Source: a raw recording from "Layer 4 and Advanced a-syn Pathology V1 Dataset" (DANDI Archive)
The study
Alpha-synuclein preformed fibrils, which seed Lewy-like aggregates as in Parkinson's disease and Lewy body dementia, were injected into mouse primary visual cortex (V1). Neuronal calcium was then imaged there in living mice, in layer 4 at 3-6 months and in Thy1-jRGECO1a mice at an advanced stage, 11-13 months.

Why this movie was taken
It is one of many runs, not chosen for what it shows, and may be uneventful. It is a spontaneous activity run in Thy1-jRGECO1a mouse 1258, 12 months after injection; the file does not say whether fibrils or control. Two-photon imaging shows jRGECO1a, a red calcium indicator in excitatory neurons that brightens when they fire and does not label aggregates. Left: fluorescence, fixed contrast. Right: same field, rise above each pixel's 30th percentile in this clip, 0% (black) to +18% (white); fine speckle is noise and embossed edges are tissue motion. The clip lasts about 60 s (150 frames, 0.4 s apart, each averaging 4 raw frames taken at 10 per second), cut from the middle of a 3000-frame run. Frames were rigidly aligned (shifts up to 4 px) and smoothed, so brief or faint events may be blurred. No scale; orientation may be rotated or mirrored.

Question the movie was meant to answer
What spontaneous calcium activity, if any, do excitatory neurons in this V1 field show at this late stage, and where and when?

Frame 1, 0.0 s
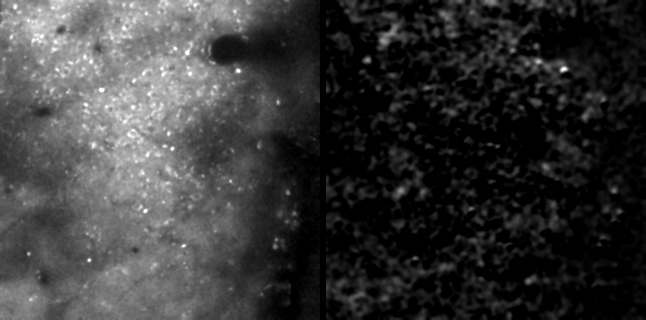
The field is a patch of V1 in a living mouse, where excitatory neurons expressing jRGECO1a sit in a dense mesh of their own dendrites and axons. When such a neuron fires, voltage-gated channels admit calcium, the indicator binds it and brightens within tens of milliseconds, and the signal then falls as calcium is cleared. In Thy1-jRGECO1a lines the half-decay after a visual response is only about 0.11-0.18 s (PMC6181368), so a signal lasting a second or more implies repeated spikes. In a spontaneous run, activity reflects recurrent cortical drive and brain state rather than a controlled stimulus. The experiment asks how much of this activity survives a year after injection, although whether this mouse received fibrils is not stated, and aggregates would be invisible here.

The network is mostly quiet at this moment. Many small bright bodies and puncta stand out from diffuse neuropil, but resting brightness alone does not mean firing; the most compact could be unresponsive indicator held in lysosomes, known for jRGECO1a in mouse V1 (PMC4846379), or age pigment. The round dark profile is probably a blood vessel, which lacks indicator and absorbs light. One compact rise beside it could be an active cell or pulsation of the vessel wall. The close-up shows only a faint, soft rise, perhaps weak neuropil or somatic calcium, barely above noise.

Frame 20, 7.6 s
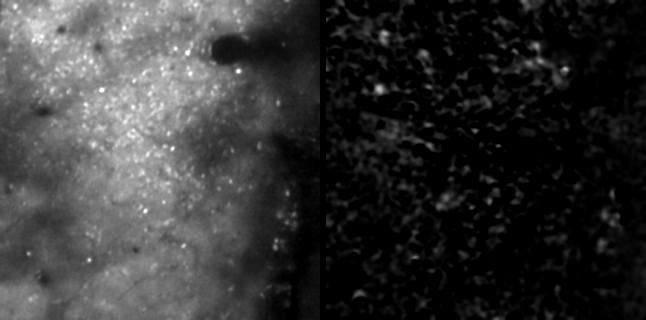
Excitatory neurons probably fire only sparsely in this interval, over a weak rise and fall shared across the field. The mesh falls to about 2-3% below its usual level by 2.4 s, brightens diffusely by 4.0-5.2 s, then subsides. Summed low-level calcium in dendrites and axons during a brief change in brain state could do this, but so could a blood-volume change; resting puncta stay sharp until about 6 s, so focal shift explains little of this first fluctuation.

The best candidate for cellular activity is a compact, soma-like spot in the bright upper region away from the vessel. Its brief rise at 4.0-4.4 s comes while the tissue is steady and fits a short bout of firing. Its return from 6.8 s is less secure, because the tissue moves then: resting puncta lose about a fifth of their contrast by 7.2-7.6 s, so a cell or bright structure could simply have shifted into the plane. Brief signals at the field margin could likewise be cells or tissue moving into view.

The spot beside the vessel stays raised in most of the frames, so a single firing transient now seems unlikely; slow drift or wall displacement fits better.

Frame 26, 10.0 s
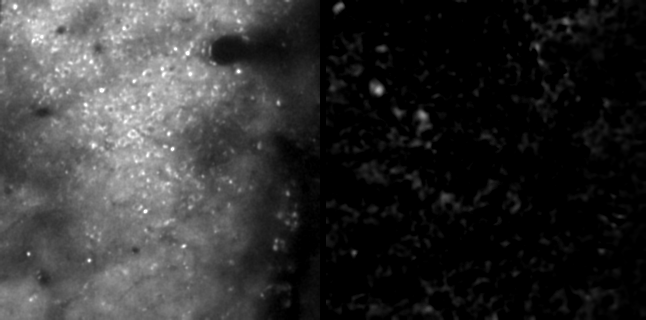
The tissue settles from a movement while one soma-like spot stays lit, so its firing is possible but not secure. The spot in the bright region away from the vessel is strongest at about 8.8-9.2 s, then dims and looks broader by 10.0 s. Resting puncta, about 20% short of their usual contrast at 7.6 s, regain nearly all of it by 9.6 s. Repeated spikes could renew calcium entry for this long, and the spot peaks after the worst of the blur. However, an elevation that lasts as long as the displacement could also be a cell held in a shifted plane.

Two compact spots nearby emerge at 9.6 s and remain at 10.0 s, when focus has largely returned, the one farther from the first being stronger. They may be neighbours recruited by shared input, but two frames cannot show that. The diffuse rise, which peaks near 8.0-8.4 s and is gone by 9.2-9.6 s, is patchy and partly embossed and falls within the movement, so it is poor evidence of neuropil activity. The new spot at the field corner has a single frame behind it.

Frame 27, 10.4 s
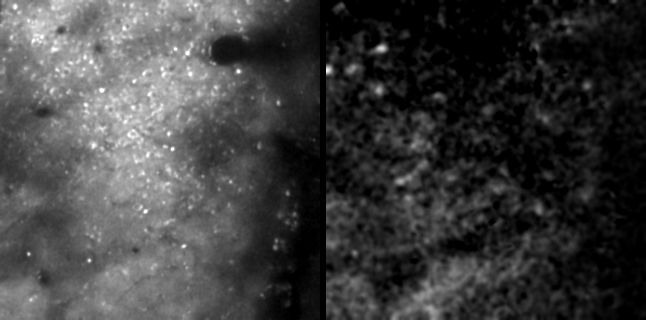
The mesh of dendrites and axons brightens again within 0.4 s, just as the earlier somatic signals fade. The rise is diffuse and strongest in the lower field, where it reaches about 5%, while the densely labelled top stays near baseline. Such a fast, broad onset fits a synchronous burst of input summed across many processes. An axial shift is a weaker explanation: when the tissue moved at about 7-8 s, resting puncta lost about a fifth of their contrast and the mesh hardly changed, whereas here the puncta hold their contrast and the mesh brightens. Because each frame blends with its neighbours, the true onset may be later and steeper.

The long-lit soma-like spot has sunk into this background. The stronger of its two neighbours has also dimmed, and the weaker no longer stands out, so any recruitment was brief. A different compact spot farther up strengthens, possibly another neuron firing. In the close-up, a short curved segment lights up along its length; it may be a dendrite or axon carrying calcium, or a displaced edge. The corner spot has nearly gone, and the new margin spot could be tissue moving into view.

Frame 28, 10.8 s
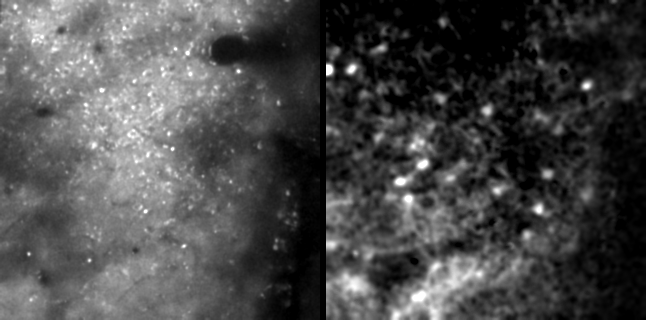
Excitatory neurons across the middle and lower field probably fire together here, the clearest population event so far. The diffuse rise seen at 10.4 s doubles to about 9% in the lower field, and a dozen or more compact spots light up with it, the brightest by 35-45% and most of them separated by tissue that rises far less. Because each frame blends with its neighbours, the two steps may be one burst confined largely to a single 0.4 s sample. Shared cortical drive, perhaps with a change of brain state, could recruit scattered cells while weaker calcium in many processes sums into the bright neuropil of the lower field. In the close-up, one spot continues into a tapering process, as a soma or thick dendrite would.

The curved segment noted earlier now resolves into two bright bodies with a faint bridge, so two neighbouring cells or swellings on one dendrite fit better than a displaced edge. Several of the brightest resting puncta in the lower field do not rise, supporting calcium over a general brightness change and suggesting those puncta are inert. Resting puncta across the field also keep the contrast they had at 10.4 s, so a focal shift explains little of this burst, even though the densely labelled top stays mostly quiet.

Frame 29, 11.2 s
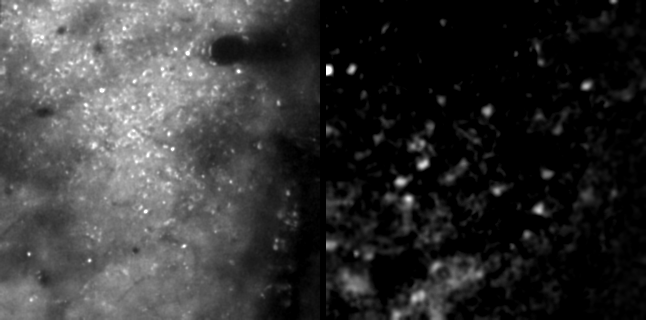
The population event is now decaying, with calcium probably being cleared after a brief shared burst. Within 0.4 s the diffuse signal in the dendritic and axonal mesh drops sharply, to about 4% below baseline across the top, and the lower neuropil keeps only about a fifth of its rise, while compact bodies keep some 60-80% of theirs and hold their positions and shapes. Thin processes, with more membrane per volume, generally extrude calcium faster than cell bodies, which could explain this order. The fall below baseline is more than clearance of the burst; it could mean that background firing in these processes pauses, although a field-wide dimming could add to it.

In the close-up, the process below one spot is still faintly visible, which supports a soma with its dendrite. The bridge between the two bright bodies shrinks to a stub on one of them, leaving two cells or one dendrite's swellings both possible. The lower neuropil clears more slowly than the rest of the mesh and outlines small round gaps, perhaps unlabelled or silent cell bodies. The two spots near the field margin fade at much the same rate as the other bodies, so they probably belong to the same event. No clear new cell joins.

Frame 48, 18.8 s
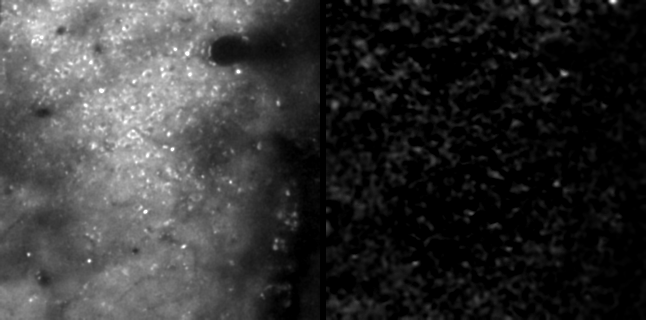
The network settles after the burst and returns to sparse firing, now in the densely labelled region that had stayed quiet. By 12.4 s the scattered bodies, margin spots included, and the lower neuropil have lost their signal, as calcium clearance would give. The mesh bottoms at about 5% below its usual level at 11.6 s and is back by 12.4 s. Resting puncta are no dimmer in this dip than at the burst's peak, so a short pause in background firing is a likely contributor, although a small optical or focal change cannot be excluded.

One compact, soma-like spot in the upper region is bright at 13.6-14.4 s, absent at 15.2 s and back in the same place at 16.4-16.8 s. This fits one neuron firing in two separate bouts, and the surrounding tissue is steady enough to make movement unlikely. A weaker neighbour joins at 16.4 s, another spot close by lights up at about 17.2-17.6 s, and a fainter mid-field body does so at 18.0-18.4 s.

The mesh rises faintly and evenly by 15 s and stays raised until 18.4 s; slow neuropil calcium or a blood-volume change could explain this. Its drop at 18.8 s comes with a small displacement and slight blurring, so movement may account for that step.

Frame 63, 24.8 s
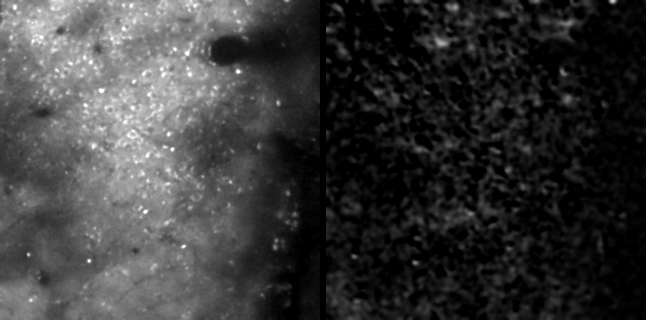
Sparse firing continues here, with one small local group and then a few single excitatory neurons active after a slow, weak rise in the surrounding mesh. Between 20.0 and 21.6 s the dendrites and axons brighten gently, most in the densely labelled top. At 21.6-22.8 s several compact bodies near the upper side margin light up close together and fade within about a second while the rest of the field has no burst, so a local cluster probably fires together. By 22.8 s the top has fallen while the middle and lower field stay raised, and by 24.8 s most of the signal has gone. Drifting input to the region would fit, but so would a slow tilt of the brain or a blood-volume change.

At 24.0 s other compact, soma-sized spots stand out as the mesh is fading. Those in the mid-field and toward the side margin are gone by 24.8 s, consistent with brief firing and calcium clearance. One near the top stays in place across both frames, suggesting longer or repeated firing. These single cells show no shared timing like the 10.8 s event. The streak above the vessel is probably wall displacement, and the spot beside the vessel remains raised, still favouring drift.

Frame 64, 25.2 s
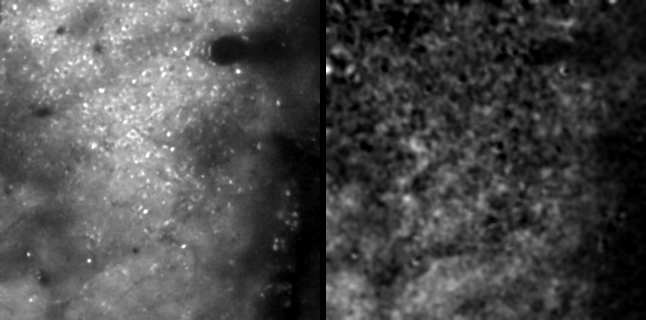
The mesh of dendrites and axons brightens across the middle and lower field within 0.4 s, while the densely labelled top rises least. This repeats the layout of the 10.4 s onset. A synchronous burst of input, summed over many processes, could start this fast. Because each frame blends with its neighbours, part of this rise may belong to an even sharper burst just following.

Some movement is visible: in the close-up, two puncta that are bright at rest now pair a bright crescent with a dark edge, as displaced objects would, and the side margin shows similar rings. The displacement is only a fraction of the puncta's width, though, and resting puncta across the field keep their full contrast, so a shift or tilt into another plane is unlikely to have brightened the whole lower field. The rise also stops sharply at a dim band, possibly the shadow of an overlying vessel.

In the close-up one small spot and several soft, soma-sized patches exceed the mesh, perhaps the beginning of somatic calcium entry. The neuron near the top that stayed lit through 24.8 s has faded, consistent with its firing ending.

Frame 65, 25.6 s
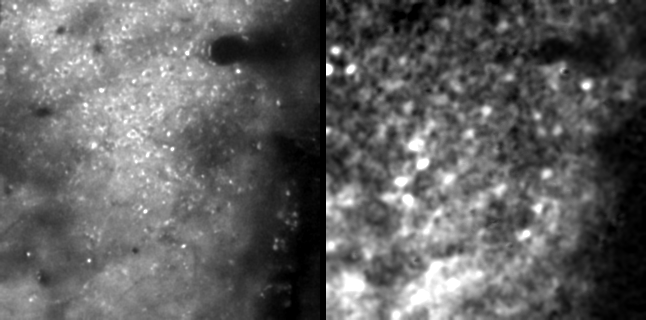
Excitatory neurons in the middle and lower field probably fire together here, in a second population event. Four compact, soma-sized bodies in the mid-field light up strongly, with weaker ones scattered toward the side and margin. All four sit exactly where soft patches were rising at 25.2 s, but each frame blends with its neighbours and the mesh rises about twice as much here as there, so the whole burst may have been confined largely to a single 0.4 s sample rather than building over two steps. About half of the bodies raised now were also raised at 10.8 s, far more than chance overlap would give, so the same neurons are probably recruited again. Shared cortical drive could do this while weaker calcium sums across the lower neuropil, now the brightest area at about 13%.

Movement explains little of this step. The two puncta that showed crescents have lost most of that edge pattern and stay dim while their surroundings brighten, again suggesting inert material, and resting puncta elsewhere keep their contrast. The top rises only weakly. The three bodies at the upper side margin brighten in step with the mid-field cells, so they probably belong to the same event despite the rings seen there earlier.

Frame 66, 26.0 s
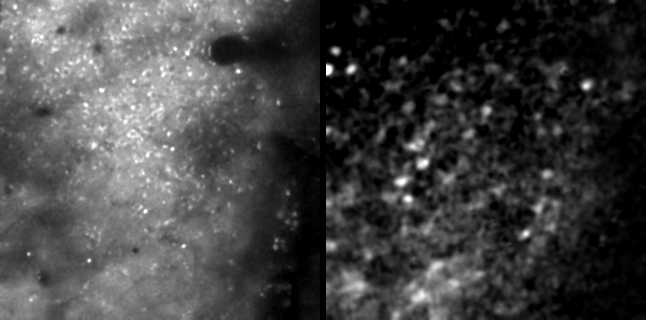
The second population event is now decaying, probably as excitatory neurons stop firing together and pumps and exchangers clear their calcium. Within 0.4 s the dendritic and axonal mesh loses over half of its rise, while the four mid-field bodies dim but stay in place. The uppermost breaks into two unequal lobes, perhaps two overlapping cells, and the lowest shrinks to a small core as the faint signal below it fades. The lower neuropil again clears last, as at 11.2 s.

Bodies keep about 70-80% of their peak while the mid-field mesh keeps little more than a third, so the bodies really do clear more slowly, as expected if thin processes extrude calcium faster. The densely labelled top drops slightly below baseline, which clearance of its own small rise cannot explain; a pause in its background firing or a small optical change could. The three bodies at the upper side margin fade at much the same rate as the mid-field cells, which fits a single shared burst.

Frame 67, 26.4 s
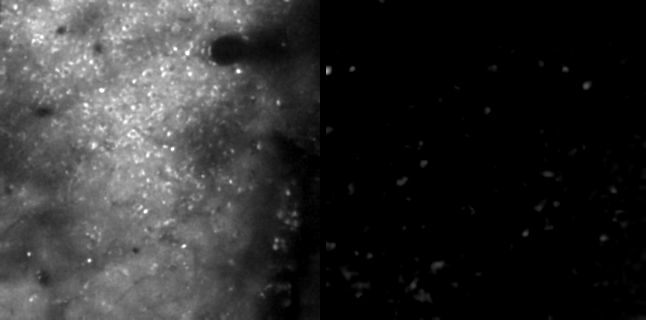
The neurons' calcium is still being cleared, and the mesh now falls below its usual level. Within 0.4 s the dendrites and axons go dark across nearly the whole field, to about 4-6% below baseline. Resting puncta lose almost none of their contrast, so a uniform loss of light explains little of this, and a shift out of focus would have dulled the puncta far more than the mesh. The better reading is that firing pauses across the network after the burst, leaving these processes with less calcium than ongoing activity normally gives them. Activity-driven blood-volume absorption usually builds more slowly and should dim the puncta too.

Compact bodies survive this loss. Two of the four mid-field cells remain clearest, one still elongated, while the uppermost has broken into faint fragments and the lowest is a dot. Because the background has dropped beneath them, their calcium is probably higher than they appear. Patches of lower neuropil also persist. Of the three upper-margin bodies, one is gone and another is much weaker, as expected if they shared the burst and are clearing too.

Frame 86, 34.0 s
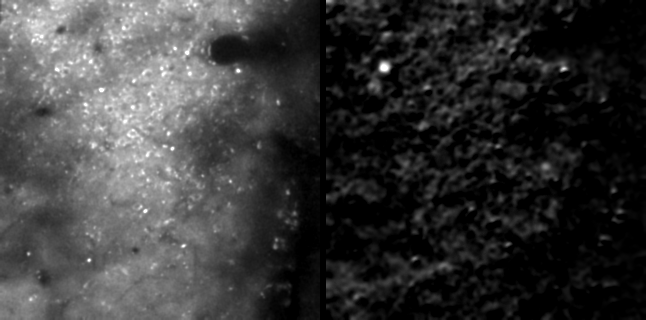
The network returns to sparse firing as the mesh of dendrites and axons slowly recovers from its dip. By 27.6 s the mid-field bodies have lost their signal, as expected once firing stops and calcium is cleared. The mesh is lowest at 26.8 s and takes about 2 s to return: the lower neuropil recovers first, while the densely labelled top is still 3-4% low at 27.6 s and near baseline by 28.8 s. So graded a recovery, with resting puncta hardly dimmed at the bottom of the dip, fits ongoing activity resuming region by region better than an axial jerk; a small blood-volume change could add to it.

Two weak spots in the upper region persist from 27.6 to 28.8 s, possibly neurons firing modestly. The mesh then rises faintly and evenly by 31.6 s, with no burst of cells. At 34.0 s one compact, soma-sized body there lights up strongly, having been indistinct at 32.8 s. It lies exactly where a neuron was lit at 13.6 and 16.4 s, so the same cell has probably fired again. Embossing shows slight movement in this frame, but the solid, round rise fits neuronal firing better. A fainter mid-field body stays slightly raised from 31.6 s.

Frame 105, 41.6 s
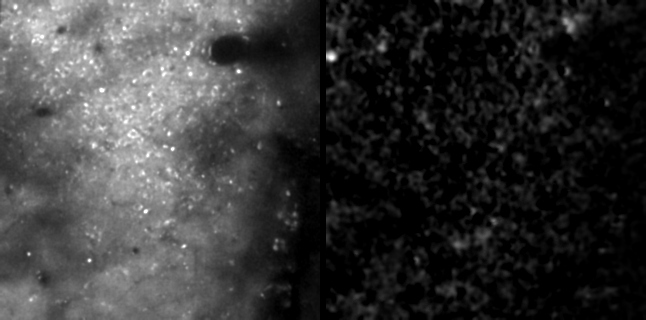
Excitatory neurons fire sparsely here, with one small cluster briefly active together. The upper cell that lit at 34.0 s is dark by 35.2 s, as expected if a short bout ended and its calcium was cleared. The tissue then moves, and resting puncta lose about 12-15% of their contrast around 38.0-38.4 s. The soma-like spot lit during the 7 s movement reappears with this one, which favours a structure carried into the plane over sustained firing. At 39.2 s a different compact, soma-sized body in the mid-field lights up strongly. Bands across the tissue and displaced edges at the side margin remain then, but its solid rise persists at 40.4 s in steadier tissue and it was absent during the earlier movement, so it is probably firing.

By 40.4 s a second body has joined it, linked by a faint curved strand, with a softer one farther up. Shared input could recruit separate neurons; the strand could also be a dendrite linking two parts of one cell. The mesh brightens diffusely at the same time, suggesting weak network drive, although axial shift could contribute.

By 41.6 s both signals are gone. A spot at the side margin has just appeared, so it could be a cell or tissue moving into view.

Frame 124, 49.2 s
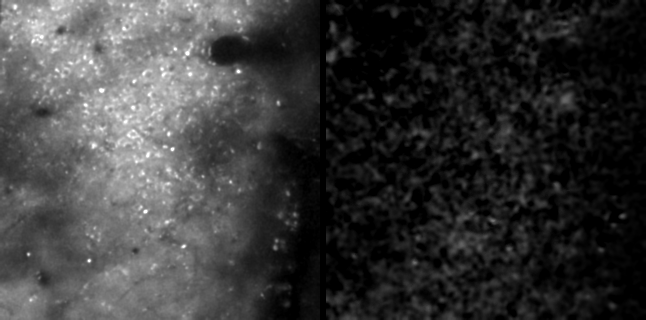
Sparse firing becomes more frequent here, passing between small, changing sets of excitatory neurons before the network quiets. At 42.8 s several compact, soma-sized bodies light up in the mid-field as the dendritic and axonal mesh brightens. By 44.0 s most have faded, one persists weakly, and others appear, including a strong one below the vessel. Three neighbours in the densely labelled upper region follow at 45.6 s, and one of them is the neuron lit at 13.6, 16.4 and 34.0 s, so that cell probably fires in recurring short bouts. Two different bodies near the top follow at 46.8 s. Resting puncta stay sharp and still throughout, so this turnover fits brief firing with calcium clearance between samples and not tissue movement.

One weaker upper cell holds its place from 44.0 to 46.8 s, where a softer body had risen at 40.0-40.4 s, so it too probably fires repeatedly. Shared drive could favour firing and raise the mesh by 2-3% at the same time; with focus this steady, axial shift is an unlikely cause of that rise, though blood volume could add to it. By 49.2 s most bodies are quiet, although a soft rise returns below the vessel where the 44.0 s cell was, possibly weak renewed firing.

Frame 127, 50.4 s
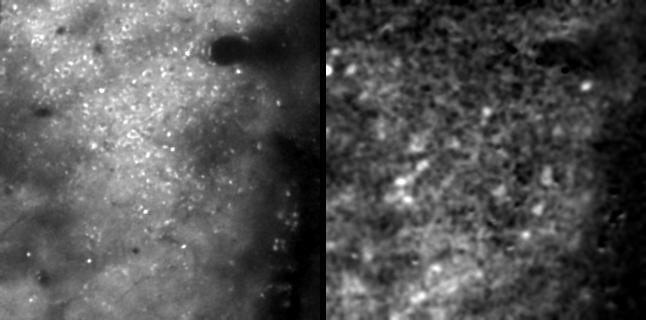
Excitatory neurons probably fire together again here, in a third population event that, like those near 10.8 and 25.6 s, follows a quieter period. The mesh of dendrites and axons brightens weakly by 50.0 s, then sharply within the next 0.4 s, most in the lower neuropil and least in the densely labelled top. Compact bodies light up with it in the mid-field, at the upper side margin and below the vessel. Recurrent cortical drive, perhaps with an arousal change, could recruit cells this widely.

In the close-up, several bodies rise around a faint patch present at 50.0 s. A tapering strand joins two of them, so one cell's soma and dendrite or closely spaced neighbours are both possible. The two apparently inert puncta do not join the surge; their dark edges show slight movement, which may add to the diffuse rise.

The soft signal below the vessel peaks at 49.6 s, then fades; the body now bright there is a different one.

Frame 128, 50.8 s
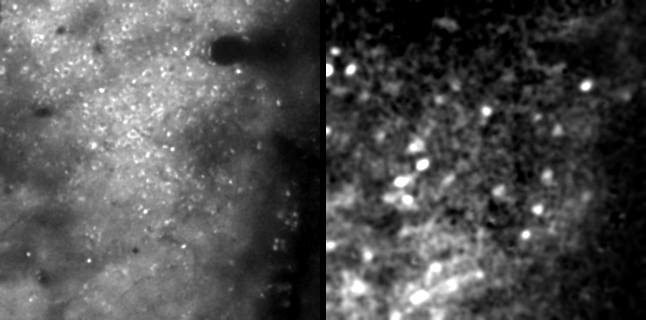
The third population event reaches its strongest somatic phase so far, with excitatory neurons probably still firing or their calcium signal still building. Over 0.4 s the compact bodies in the mid-field, at the upper side margin and below the vessel brighten in place, the best isolated by some 35-50%, and weaker ones emerge between them. Meanwhile the mesh falls back to baseline across the densely labelled top and thins slightly in the mid-field, so a general brightness gain cannot explain the somatic rise. Resting puncta keep nearly all of their contrast and displaced edges at the opposite margin have weakened, making movement less likely. Faster calcium clearance from thin processes, or an earlier end to their input, could produce the split.

More than half of the bodies raised here were also raised at 10.8 s and as many at 25.6 s, in far greater number than chance would give, so many of the same neurons are probably recruited each time. In the close-up, the strand has shrunk to a stub on the lower body, favouring two neighbouring cells, one with a dendrite. The uppermost member of this group is two-lobed, like that at 25.6-26.0 s. The lower neuropil remains raised, with bodies along a streak that could be a process or vessel edge.

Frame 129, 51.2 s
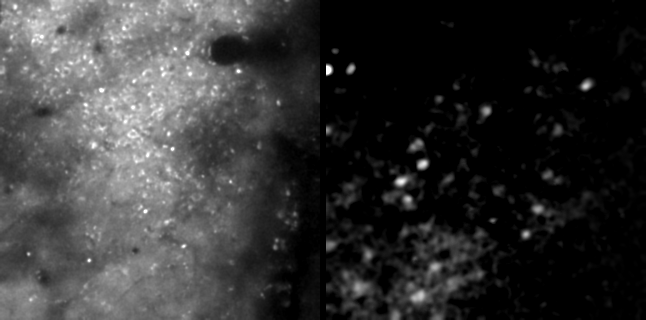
The third population event is now fading, with the excitatory neurons probably firing less and clearing calcium. Within 0.4 s the dendritic and axonal mesh falls to baseline or below almost everywhere outside the lower neuropil, while the four mid-field bodies dim in place. The best isolated of them drops from about 48% to 27% above rest, three times the fall in the mesh around it, so most of that dimming is lost somatic calcium. Two of the three upper-margin bodies stay bright as the third shrinks.

A mesh drop that outpaces the bodies, with the lower neuropil clearing last, also followed the events at 10.8 and 25.6 s. A fall below baseline is more than clearance of the burst; its recurrence suggests something coupled to the bursts. Resting puncta lose only about 2% in this step while the mesh loses about 6%, so loss of light or focus can explain only part of it. A shared pause in firing that leaves the processes with less calcium than usual fits better. Blood-volume absorption would usually lag more.

In the close-up, the four bodies match the 25.6 s layout, including the two-lobed uppermost one, supporting repeated recruitment of the same cells. The lower streak breaks into soft patches, leaving its identity unresolved.

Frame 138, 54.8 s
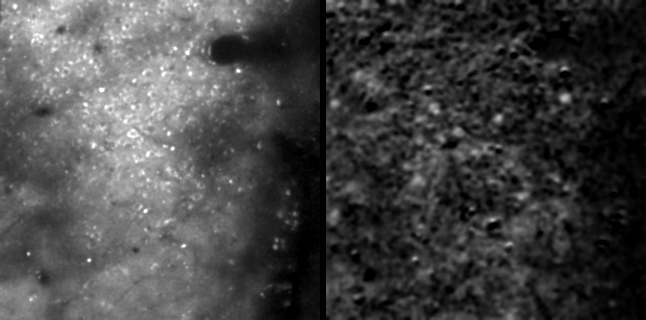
The third population event ends, and the network returns to sparse firing as the mesh of dendrites and axons recovers. At 51.6-52.0 s nearly the whole field lies 5-8% below its own baseline, which hides the four mid-field bodies. They stay absent when the mesh returns at 52.8 s, so their calcium has probably been cleared. The mesh climbs back over about 0.8 s, in the densely labelled top as well, faster than after 26.4 s. Resting puncta lose only about 2% meanwhile, so neither an optical dip nor a focal shift accounts for most of it; a network-wide pause in firing that then ends would.

A curved segment visible through the dip becomes a compact body by 52.8 s and fades by 53.6 s, possibly a separate neuron firing briefly. By 54.4 s two soma-like spots appear: the upper mid-field one dims by 54.8 s, while the one below the vessel, in the place of the cell lit at 44.0 and 49.6 s, strengthens, suggesting independent firing. The mesh brightens too, but paired bright and dark edges on resting puncta show movement, so that diffuse rise and the faint strands in the close-up are not secure evidence of calcium activity.

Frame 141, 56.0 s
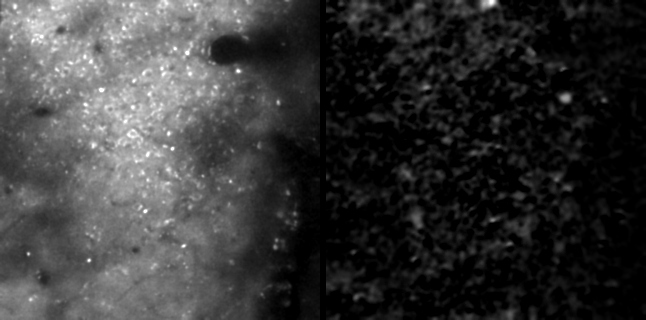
Excitatory neurons keep firing sparsely here while the mesh of dendrites and axons loses its diffuse signal, reaching baseline or below across much of the field by 56.0 s. The bright and dark edges on resting puncta weaken over the same 1.2 s, and the faint strands are gone by 55.6 s. This supports the earlier caution that returning tissue movement, more than calcium clearance, shaped that rise. No group of cells lit up with it, so a brighter mesh alone is poor evidence of population firing.

The soma-like body below the vessel stays compact and in place throughout, as if repeated spikes keep renewing its calcium. In the close-up, a softer body emerges at 55.2 s, peaks at 55.6 s and dims by 56.0 s, probably one short bout in a cell slightly out of focus. At the top margin, another spot appears at 55.6 s and strengthens at 56.0 s; firing is likely, but tissue entering view remains possible.

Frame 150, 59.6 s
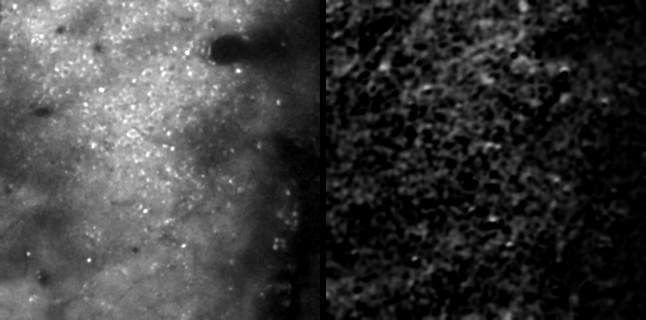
Sparse firing passes between individual excitatory neurons, with no fourth population event before the clip ends. As the mesh of dendrites and axons dips below baseline at 56.8 s, the sustained body below the vessel disappears while a neighbour is bright. The first returns at 57.6 s, strengthens by 58.4 s and then fades, suggesting separate bouts in two cells.

One upper mid-field neuron probably fires strongly: its compact signal appears at 57.2 s, exceeds the display ceiling at 57.6 s and dims by 58.4 s. A short chain then extends from it, either a dendrite or closely packed neighbours. Two other bodies light up toward the upper side margin at 58.4 s. Almost all are quiet by 59.2 s, consistent with calcium clearance. The top-margin spot is gone by 56.8 s, so it was brief or left the view.

At 59.6 s the densely labelled top brightens with streaks and displaced edges, better explained by tissue movement than renewed firing.

